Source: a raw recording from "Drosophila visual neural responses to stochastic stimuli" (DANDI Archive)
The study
The authors image motion-detection neurons in the optic lobe of living fruit flies viewing visual stimuli, and alter ion channel expression in single cell types to ask how input timing sets speed tuning. T4 (light edges) and T5 (dark edges) are direction-selective; Mi4 is an inhibitory input to T4.

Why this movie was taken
One of many recordings across genotypes. By its label (T4T5_GC6f_Mi4) this female is a genetic control: Mi4 driver, no manipulation. T4 and T5 express GCaMP6f, brighter when calcium rises; two-photon, 930 nm. Left: fluorescence, fixed contrast. Right: dF/F against each pixel's 25th percentile, -100% (black) to +416.5% (white), dim pixels damped. The clip covers 0-59.69 s, raw frames 1-780 of 12762, 4 averaged per frame (about 0.31 s; assumes 13 Hz, though the series header says 3 Hz). Stimulus content and timing are not stored; scale unknown; view may be rotated or mirrored. Frames appear already motion-corrected; 182 raw frames shifted over 8 px were moved back, their lost parts left black, so margins and jumps can be artefacts. Horizontal stripes or uniform flicker are probably stray stimulus light. Bleaching is uncorrected.

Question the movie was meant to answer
Does T4/T5 calcium change during the session in this control fly, and if so where and when?

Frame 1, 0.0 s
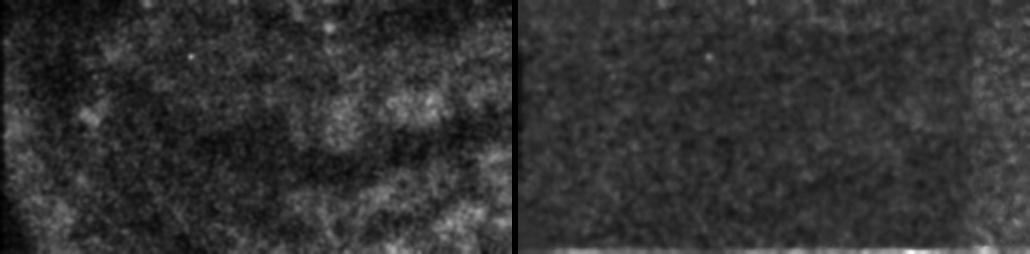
T4 and T5 neurons, the fly's first strongly direction-selective motion detectors, carry GCaMP6f here, so brightness reports their calcium. T4 dendrites in the medulla compare inputs from neighbouring points in visual space for moving light edges, and T5 dendrites in the lobula do the same for dark edges. From other work, slower or delayed signals, including inhibition from Mi4 onto T4, help cancel motion in the wrong direction, and both cell types send axons to four lobula plate layers, each tuned to one direction. The study asks whether the timing of such inputs sets speed preference. This control carries the Mi4 driver without a channel manipulation, so its responses should show the normal circuit.

At the start, the labelled neurites are dim and patchy, forming two bands that run roughly parallel with a darker gap between them. These are probably T4/T5 terminals in lobula plate layers, though anatomy alone cannot confirm that here. The dF/F is nearly uniform and close to baseline, with no layer or cluster of terminals standing out, so the population appears quiet or only weakly active. The bright strip along one edge and the raised, grainy margin beside it are probably motion-correction effects rather than calcium.

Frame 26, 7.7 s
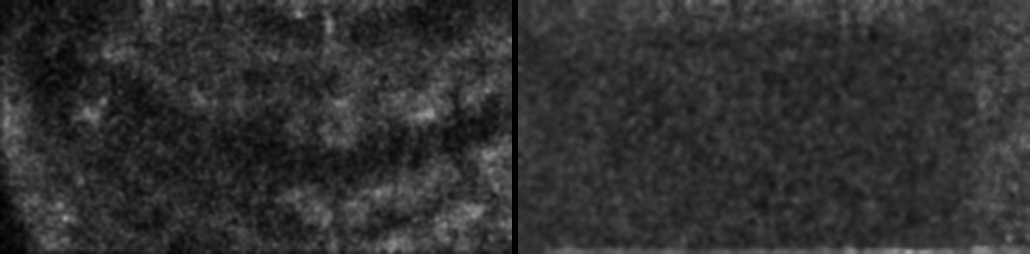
The T4 and T5 population stays quiet through these first eight seconds. Both bands of neurites keep their shape and the dark gap between them, and the brighter patches within them only flicker from moment to moment. No patch, presumed layer or cluster of terminals holds a rise in dF/F. GCaMP6f typically takes some tenths of a second to decay, so a strong, sustained response across a layer should have lasted over several frames and stood out.

This fits how T4 and T5 behave in other work: they have little resting calcium signal and respond mainly when an edge moves in their preferred direction. The fly is probably seeing no effective motion yet, or responses too weak or local to rise above the noise; without stimulus timing these cannot be separated. The slight overall dimming could be bleaching or a small focus shift, and the raised dF/F along the tissue margins is probably from motion correction, so neither shows a calcium change.

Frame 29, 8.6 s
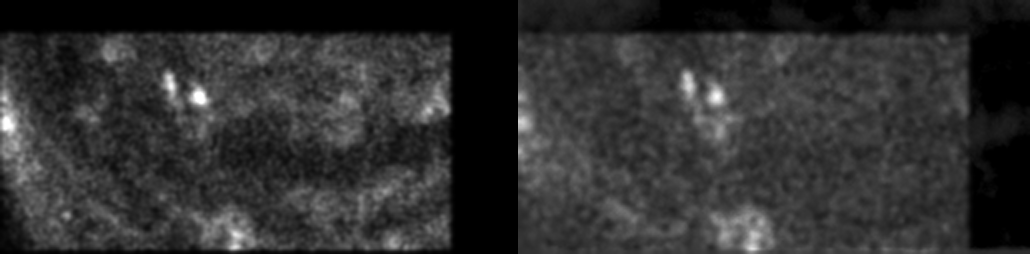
The first strong local signal appears: two neighbouring compact spots, dim at 7.7 s, are bright by 8.0 s, peak near 8.3 s and stay bright at 8.6 s. A diffuse patch beside them and a site at the opposite tissue margin rise with them, while a separate cluster of neurites at the lower tissue margin builds more slowly through 8.6 s. The two presumed terminal bands show no comparable rise in dF/F, so this is not a layer-wide motion response.

Calcium entering a few T4/T5 neurites probably produces this fast, local rise. From 8.0 s a faint even glow also begins to build in the dimmest regions, probably stray light from a brightening screen. A light edge entering a small part of visual space would explain both, and would point to T4. Movement of the brain is the less likely cause: the spots are bright about 0.6 s before the black margins at 8.6 s mark a large corrected displacement, and resting landmarks in the bands keep their place and contrast. A slight change in depth could still help bring the thin curved processes at the margin into view.

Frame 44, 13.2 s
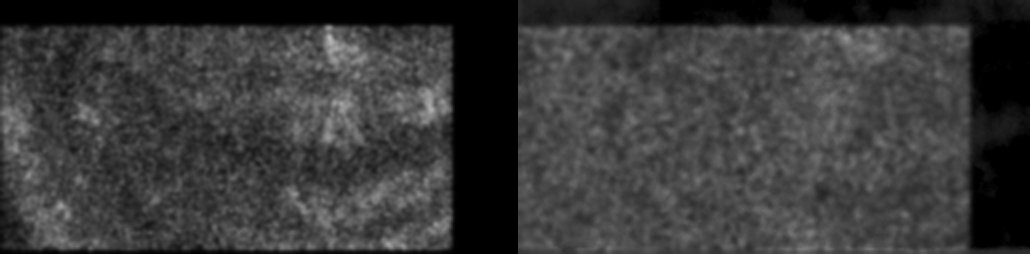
The T4/T5 neurites now activate in short local bursts that move from one site to another, as expected if a moving edge drives successive points in a retinotopic map. The paired spots fade from 9.2 s and are gone by 10.2 s, while a patch in the upper band rises, peaks near 10.2 to 10.5 s and declines through 12.3 s. Activity then runs along the tissue beside the opposite margin: a compact group at the resting clump is bright at 11.1 s, a larger neighbouring patch is strongest at 11.7 s, and by 12.3 s a weaker one nearer the lower margin has taken over. By 13.2 s no strong local response remains, apart from a fading patch at the upper tissue margin.

The even background glow keeps building from 8 to about 12 s, roughly doubling the darkest regions, so the screen is probably still brightening while these sites fire in turn. That fits a light edge sweeping across it and recruiting mainly T4, although a depth change could still add to some signals. The lower band barely responds, perhaps because its neurites prefer another direction or dark edges. Thin curved processes brightening at 11.7 s could be active fibres or a brief focus change.

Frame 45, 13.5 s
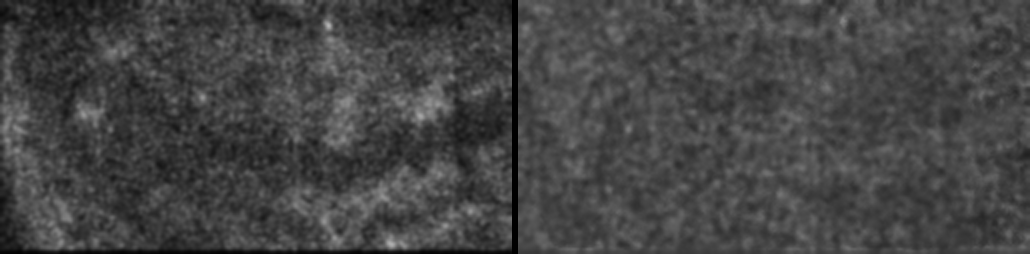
The T4/T5 neurites are back near resting calcium. At 13.5 s no site stands out in dF/F across either presumed terminal band, and the faint rise near the upper tissue margin at 13.2 s has gone. The brighter clumps in the upper band and the oblique lower band remain in raw fluorescence without a matching local rise, so they probably reflect dense or strongly labelled neurites rather than ongoing activity. A return to rest fits GCaMP6f decaying once drive stops, perhaps because an edge has crossed and left this part of visual space.

The whole dF/F image nevertheless stays about 40% above its level in the opening seconds, in dark regions as well as labelled ones. This is probably stray light from a screen that has become brighter, not tonic calcium in the cells.

The largest change, tissue reappearing along two edges, comes from the end of a motion-correction shift and is not a calcium response. Resting landmarks line up before and after it, so it gives little sign of a large change in depth.

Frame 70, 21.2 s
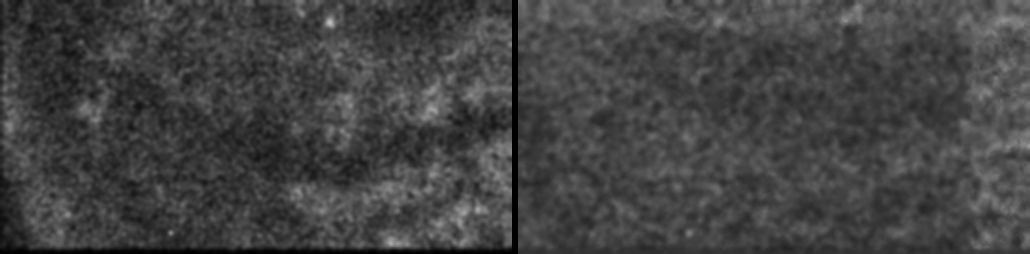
The T4/T5 neurites stay mostly near resting calcium for these eight seconds, with one modest response early on. The lower band's oblique cluster and neighbouring terminals brighten from about 14.5 s, peak near 15.4 s and return to rest by about 17.5 s. The rise is several times weaker to the eye in dF/F than the bursts between 8.3 and 12.3 s, but in raw fluorescence it clearly exceeds the noise. Other landmarks keep nearly the same contrast and position, so it is probably calcium entering a few terminals rather than a focus change. The upper band and the dark gap show no sustained response.

The even background glow stays high and nearly constant, with the same added light in dense and dim tissue. The screen is therefore probably bright and unchanging, and the quiet shows that steady light alone does not keep T4/T5 active. That is what neurons tuned to moving edges should do.

The raised dF/F at one margin ends at a straight border that crosses the tissue regardless of its layers, so it probably reflects baselines lowered by motion-correction losses rather than active neurites.

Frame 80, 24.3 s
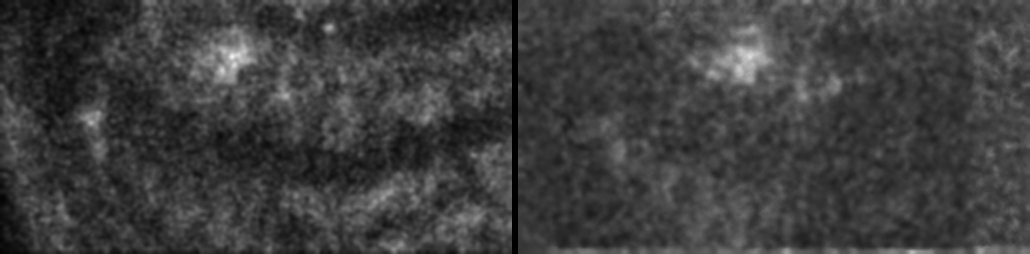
The T4/T5 neurites become active again, with calcium rising at separate sites in sequence. A compact spot near one end of the bands and the short process trailing from it are at rest at 22.8 s, rise at 23.1 s and are intensely bright by 23.4 s, with the spot's dF/F near the top of the display range. They start to weaken at 23.7 s and are almost back to baseline at 24.3 s, when a broader patch in the upper band lights up. A fainter site in that band rises with the spot and persists, while the lower band barely responds.

The spot brightens on a clump already visible at rest, then fades while both bands stay in place and no large displacement occurs. This favours calcium entry and GCaMP6f decay over movement. The even background glow, steady until about 21 s, falls by a third at its darkest points through this bout, so the screen is probably dimming. A dark edge crossing neighbouring receptive fields would recruit these neurites in turn and would point to T5, as T5 cells respond to moving brightness decrements [PMC5582866]. Polarity is inferred from stray light, so this remains probable rather than shown.

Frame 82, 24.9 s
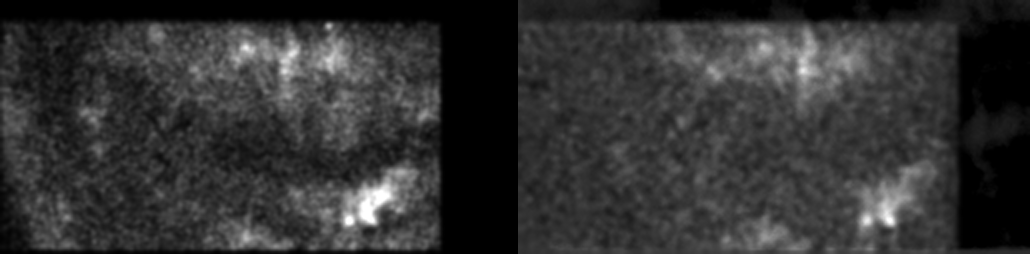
The T4/T5 response now spreads along the upper band and, for the first time, strongly recruits the lower one. The upper patch intensifies at 24.6 s, then breaks by 24.9 s into several foci and a short process, extending farther from the end where the compact spot fired at 23.4 s. The oblique cluster in the lower band, dim but visible at 24.3 s, brightens at 24.6 s and becomes the strongest signal at 24.9 s, while a weaker patch persists at the lower margin.

Neighbouring neurites activating in turn fits an edge sweeping across the retinotopic map, and the background glow is still falling, so it is probably a dark edge driving T5. If the bands are different layers, both responding suggests motion with more than one effective direction. The lower band's silence while the screen brightened may mean that its neurites in this plane prefer dark edges. A large corrected displacement coincides with this rise, but resting landmarks stay aligned at nearly the same contrast and only particular sites brighten, which favours calcium; a small depth change could still contribute.

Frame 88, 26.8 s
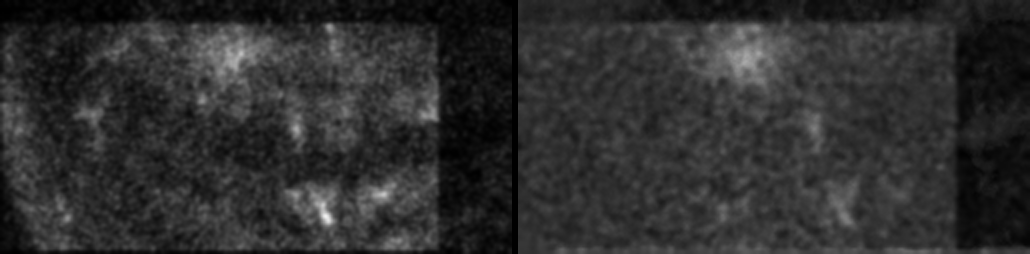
Calcium in T4/T5 neurites now falls at the sites that peaked first while neighbouring ones take over. The lower band's oblique cluster holds near its peak until 25.5 s, then dims by more than half by 26.2 to 26.5 s, with dF/F near baseline by 26.8 s. Its drive therefore probably lasted to about 25.5 s, with GCaMP6f decay after that. In the upper band, the response moves to its farthest focus at 25.2 s. From 25.5 s a broad patch nearer the end that fired at 23.4 s takes over, lasting through 26.8 s. A short process at the edge of the gap rises from 26.2 s, and a forked group beside the fading cluster climbs from 26.2 s and is still rising at 26.8 s.

Both bands' activity thus shifts toward that same end, perhaps because the motion reversed or a second edge arrived. The large corrected displacement stays nearly constant while these sites rise and fall independently, which weakens any explanation by depth change and favours calcium.

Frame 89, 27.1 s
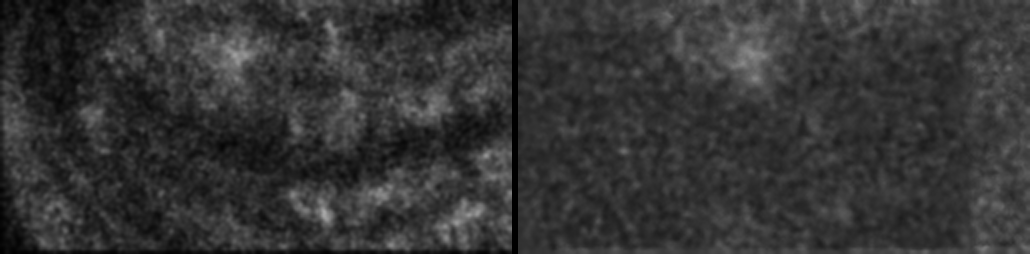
The T4/T5 response is winding down but has not ended. The broad upper-band patch that took over at 25.5 s still holds raised calcium at 27.1 s, weaker and with its strongest part in a smaller core, as expected if drive to these neurites is tapering while GCaMP6f decays. The short process at the edge of the gap and the forked group beside the oblique cluster lose more than half their signal within 0.3 s, though a weak rise remains at both. The oblique cluster stays visible in raw fluorescence, so dense labelling probably accounts for most of what remains there.

The large corrected displacement ends in this same interval, bringing tissue back along two margins. The upper patch and the weak remainder at the other two sites persist across that jump, which supports calcium; a small focus change could have hastened the drop at the two thin sites. The background glow is almost back to its lowest level, so the screen is probably nearly dark. Raised dF/F in the restored margin probably reflects a lowered baseline.

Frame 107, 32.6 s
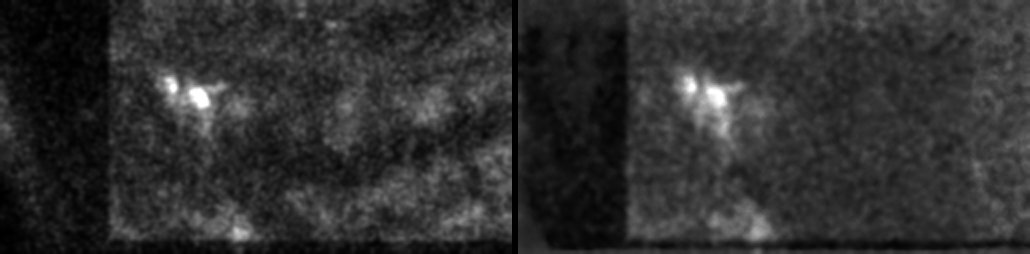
The last T4/T5 response ends, the neurites rest for about four seconds, and a strong local signal then appears. The upper-band patch has lost most of its dF/F by 28.0 s. With the bands in place and no large displacement, that decline fits GCaMP6f decaying after drive stops. dF/F stays flat through 31.7 s while the background glow stays low, so these neurites settle near resting calcium on a probably dark, unchanging screen.

Two neighbouring spots with short branches begin to rise at 32.0 s and are intensely bright by 32.3 s; a weaker cluster lights up at the lower tissue margin by 32.6 s. The presumed terminal bands barely respond. This repeats the 8.0 to 8.6 s pattern at the same places, about 24 s later, so the same few neurites have probably been recruited again. The background glow starts to rise with them, as it did then, which fits a light edge returning to their part of visual space and driving T4.

A large corrected displacement appears only at 32.6 s, after the spots are already bright, so it did not produce their rise. The spots had no clear resting counterpart, so a small depth change could still add to their brightness.

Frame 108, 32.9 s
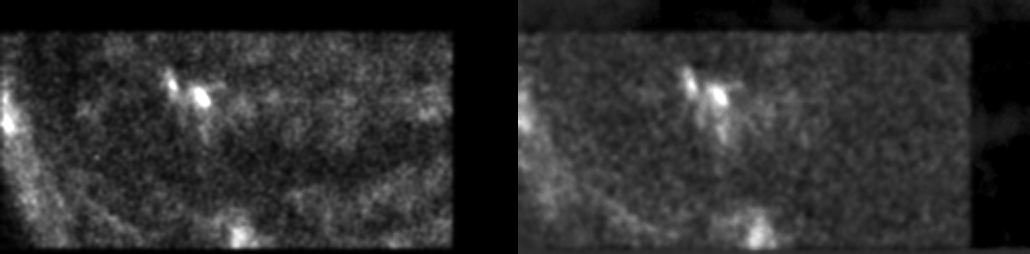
The few T4/T5 neurites that lit up by 32.3 s keep their high calcium signal, and the cluster at the lower tissue margin strengthens into a brighter, more compact core. The paired spots stay bright, with one now more elongated and the branch below them still raised. The two presumed terminal bands show no dF/F rise and look slightly dimmer in raw fluorescence, so the activity remains local rather than spreading across a layer.

The correction shift flips from one direction to the other within this 0.3 s, while the spots hold their place relative to the bands. So large a swing without a matching change in the tissue suggests that at least part of it is an error of the motion correction rather than brain movement. Signal held for 0.3 s fits continued drive or slow GCaMP6f decay. The dimmer bands leave room for a small focus change, but not for one large enough to explain the spots alone.

The bright strip at the opposite margin was already present at 32.3 s, before the shift, and it stands well above its resting level in raw fluorescence. It probably contains active neurites, though some change in focus at the tissue edge may add to it.

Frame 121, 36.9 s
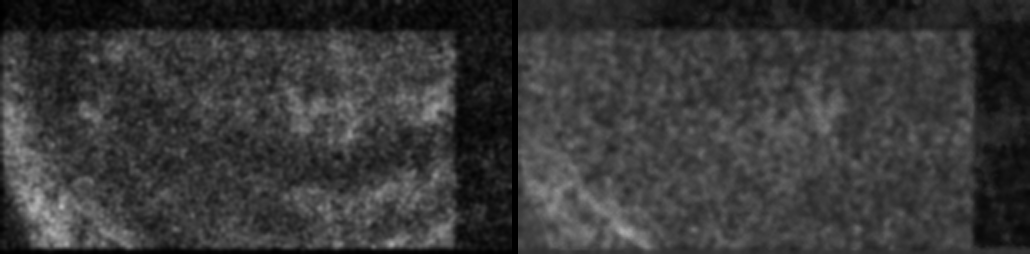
The T4/T5 neurites pass activity from the paired spots to other sites, then settle toward rest. The spots fade over nearly two seconds; the lower-margin cluster fades too, but flares once more at 34.8 s. By 34.2 s, a patch in the upper band and another at the tissue margin above it are active. From 34.5 to 35.1 s, a more diffuse rise spreads back along the upper band toward the spots. At 35.4 s the spots fire strongly again together with a compact group beyond them, and both weaken at 35.7 s. Only the upper-band core remains clear at 36.3 s, and it is almost gone by 36.9 s. The lower band stays quiet.

The spots-to-upper-band order repeats that of 8.3 to 10.2 s, and the background glow again builds throughout, so a light edge has probably recruited T4 again. The later return to the spots is new, so the motion may not be identical. The correction shift holds nearly constant while separate sites rise and fall, favouring calcium over depth. The strip at the opposite margin rises and declines alongside the other sites in raw fluorescence, so it too is probably active rather than a baseline effect.

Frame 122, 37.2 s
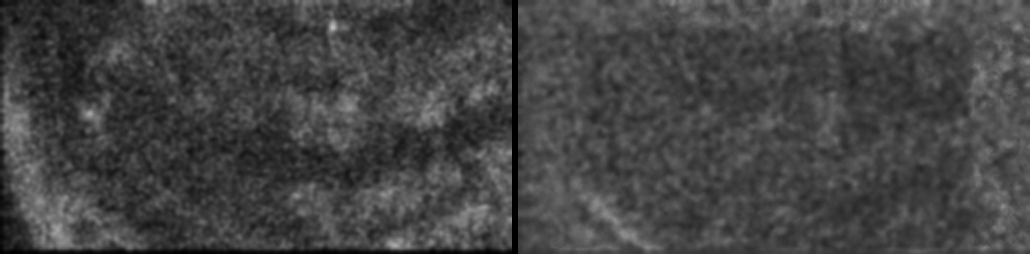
The T4/T5 neurites are nearly back at resting calcium. Only the upper-band core keeps a faint dF/F rise, weaker than at 36.9 s, as expected if GCaMP6f is still decaying after drive stops. The lower band shows no response. The small clump near one end of the bands and a compact point above the upper band look brighter in raw fluorescence, but without a clear dF/F rise they are probably dense labelling or slightly better focus.

The sustained displacement ends here, returning tissue along two margins; its raised dF/F stops at straight borders and probably reflects a lowered baseline. As near 13.2 and 27.1 s, the displacement ends as the bout of activity finishes. The fly may move while the stimulus drives these cells, or the motion correction may be misled by the bright response and the changing stray light.

The general lift in dF/F across the whole field is the even background glow, now almost at its bright level, rather than tonic calcium. The oblique marginal strip outlasts the shift as a weak, declining signal, so it does not depend on the displacement; it is probably fading calcium in neurites at the tissue edge.

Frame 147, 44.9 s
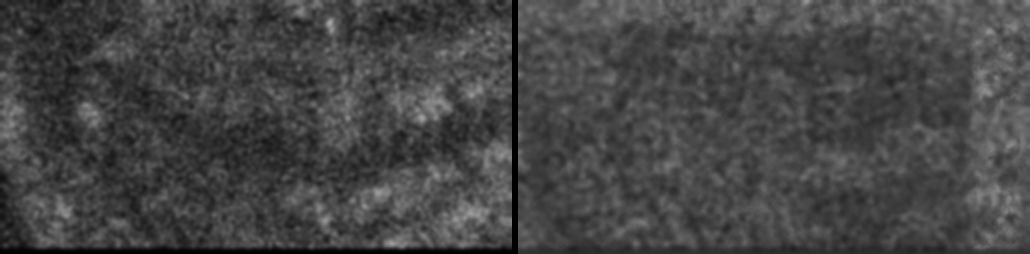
The T4/T5 neurites return to resting calcium and stay there for nearly eight seconds. The faint dF/F left in the upper-band core at 37.2 s is gone by 38.5 s, as expected once drive stops and GCaMP6f finishes decaying. After that, neither presumed terminal band, nor the sites of the paired spots and lower-margin cluster, holds a rise above the noise. The clump that fired at 23.4 s stays visible in raw fluorescence without matching dF/F, so it is probably densely labelled rather than active.

The even background glow levels off by about 38 s and then holds at its bright level. The screen is thus probably bright and unchanging, and these neurons stay silent although light is reaching the eye. This is the behaviour expected of cells that need a moving edge, and it links the bouts to changes in screen light rather than to its level. No large displacement appears in these frames either.

The oblique marginal strip fades by 38.5 s, at much the same time as the last upper-band signal, which fits decaying calcium in neurites at the tissue edge.

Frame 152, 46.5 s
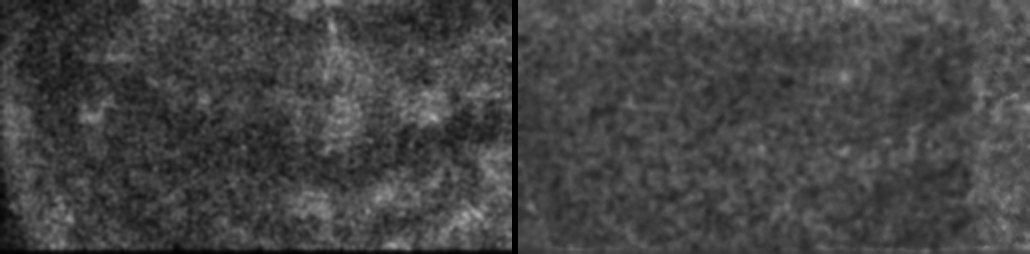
The T4/T5 neurites remain near resting calcium, extending the silence that began around 38 s to about eight seconds. Neither presumed terminal band holds a dF/F rise between 44.9 and 46.5 s, and the sites of the earlier bursts stay at baseline.

At 46.5 s, one small point between the thin process at the upper tissue margin and the upper-band patch rises faintly in dF/F. It appears in a single frame and is far weaker than the spots at 23.4 or 32.6 s, so it could be the start of calcium entry into one neurite or just noise. The upper-band patch and that process also look clearer in raw fluorescence, while the resting clump near the other end changes shape without a matching dF/F rise. A slight focus shift could explain both. Only persistence or spread to neighbouring neurites would make this a new response.

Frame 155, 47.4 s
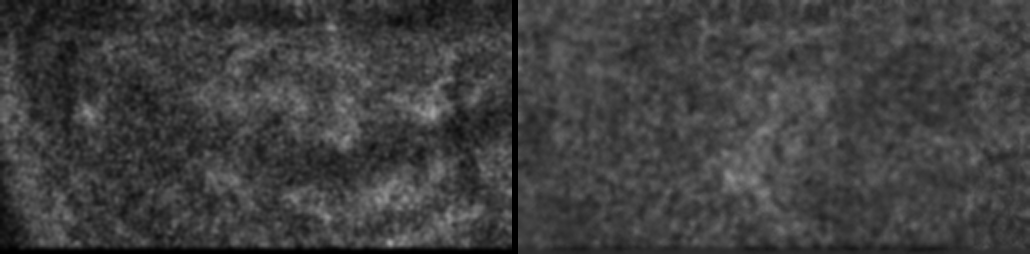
The T4/T5 neurites break their silence with a brief, weak response that starts in the upper band and moves across the gap. At 46.8 s, calcium rises along a streak from the upper tissue margin into the upper band, and more weakly in the tissue across the gap, just beyond the near end of the lower band. By 47.1 s, the streak has shrunk to a compact focus, while a diffuse rise spreads across the gap in the direction of the isolated resting clump. At 47.4 s, the upper focus has faded and a small patch farther along in that direction is strongest. The lower band's oblique cluster stays close to rest.

This progression fits a moving edge driving neighbouring receptive fields, with GCaMP6f decay behind the advance. The background glow has begun to fall, most clearly in the darkest regions, so the edge is probably dark and the neurites probably T5. A large corrected displacement accompanies the first two steps, so a depth change could contribute, but the advance continues as it ends, favouring calcium. The faint point at 46.5 s was plausibly the start of this response.

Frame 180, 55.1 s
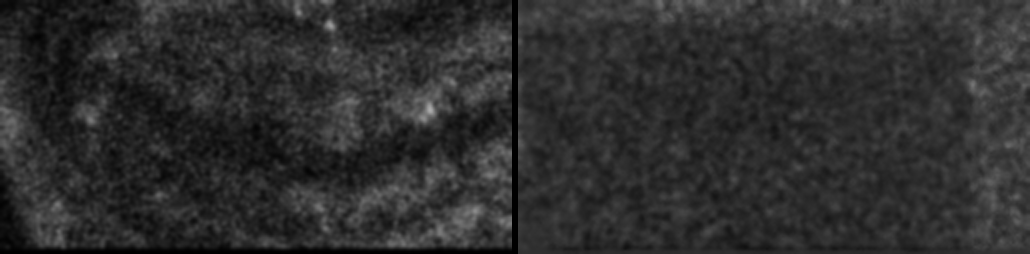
The response that began at 46.8 s grows, strongly recruits the lower band, and then falls silent. At 48.0 s a compact focus fires between the gap and the isolated resting clump, and by 48.3 s three foci are active there while the lower band's oblique cluster rises. At 48.6 s the cluster is bright and the foci have moved closer to the clump, which itself fires at 48.9 s. A streak at the upper band's edge joins at 48.9 to 49.2 s, as does a group in the lower band's far part. The foci fade by 49.8 s, while the oblique cluster is still active. By 51.1 s the strongest signal is an intense forked group beside it, nearer the clump; this is weaker at 52.6 s and gone by 53.8 s. dF/F is flat at 55.1 s.

The background glow drops to its low level by about 52.5 s, so a dimming screen, probably with dark edges driving T5, accompanies the whole response. The order from oblique cluster to forked group repeats that of 24.9 to 26.8 s at the same places. Separate foci fire at once, so a single advancing edge is too simple; several edges or several tuned layers are probably involved. No large displacement appears in these frames, which favours calcium over depth and shows that activity does not require such shifts.

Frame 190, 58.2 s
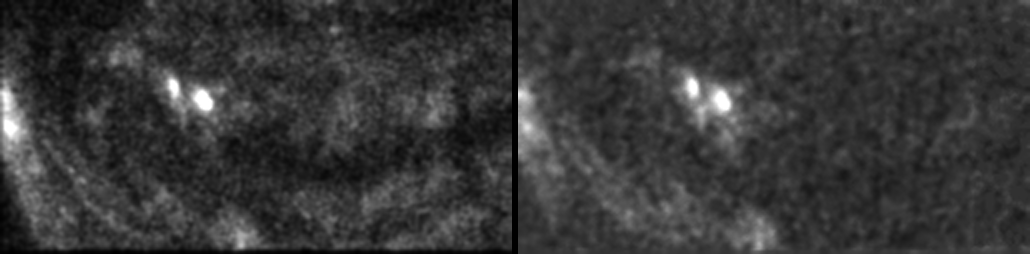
A few T4/T5 neurites fire again after about four seconds near resting calcium, and they are probably the same ones active at 8.3 and 32.3 s, because they lie at the same places. dF/F stays flat from 55.1 to 57.2 s. The paired spots then rise by 57.5 s, peak near 57.8 s and are still intense at 58.2 s, with branches below them and the lower-margin cluster also raised, while the presumed terminal bands stay near baseline.

The paired spots return about every 24 to 25 s, and the lower band's oblique cluster also recurred about 24 s apart. Each return of the spots coincides with the start of a rise in the even background glow, which is again building from 57.5 s. This favours a repeating brightening of the screen, probably a light edge driving T4 in fixed receptive fields, over spontaneous activity.

At 57.5 s the resting clump and upper point still hold position, which supports calcium. Thin curved processes at the opposite margin appear with the spots, and by 58.2 s the clump and bands look slightly dimmer. A small focus shift could therefore add to the later signal, though active fibres at the margin would look similar.

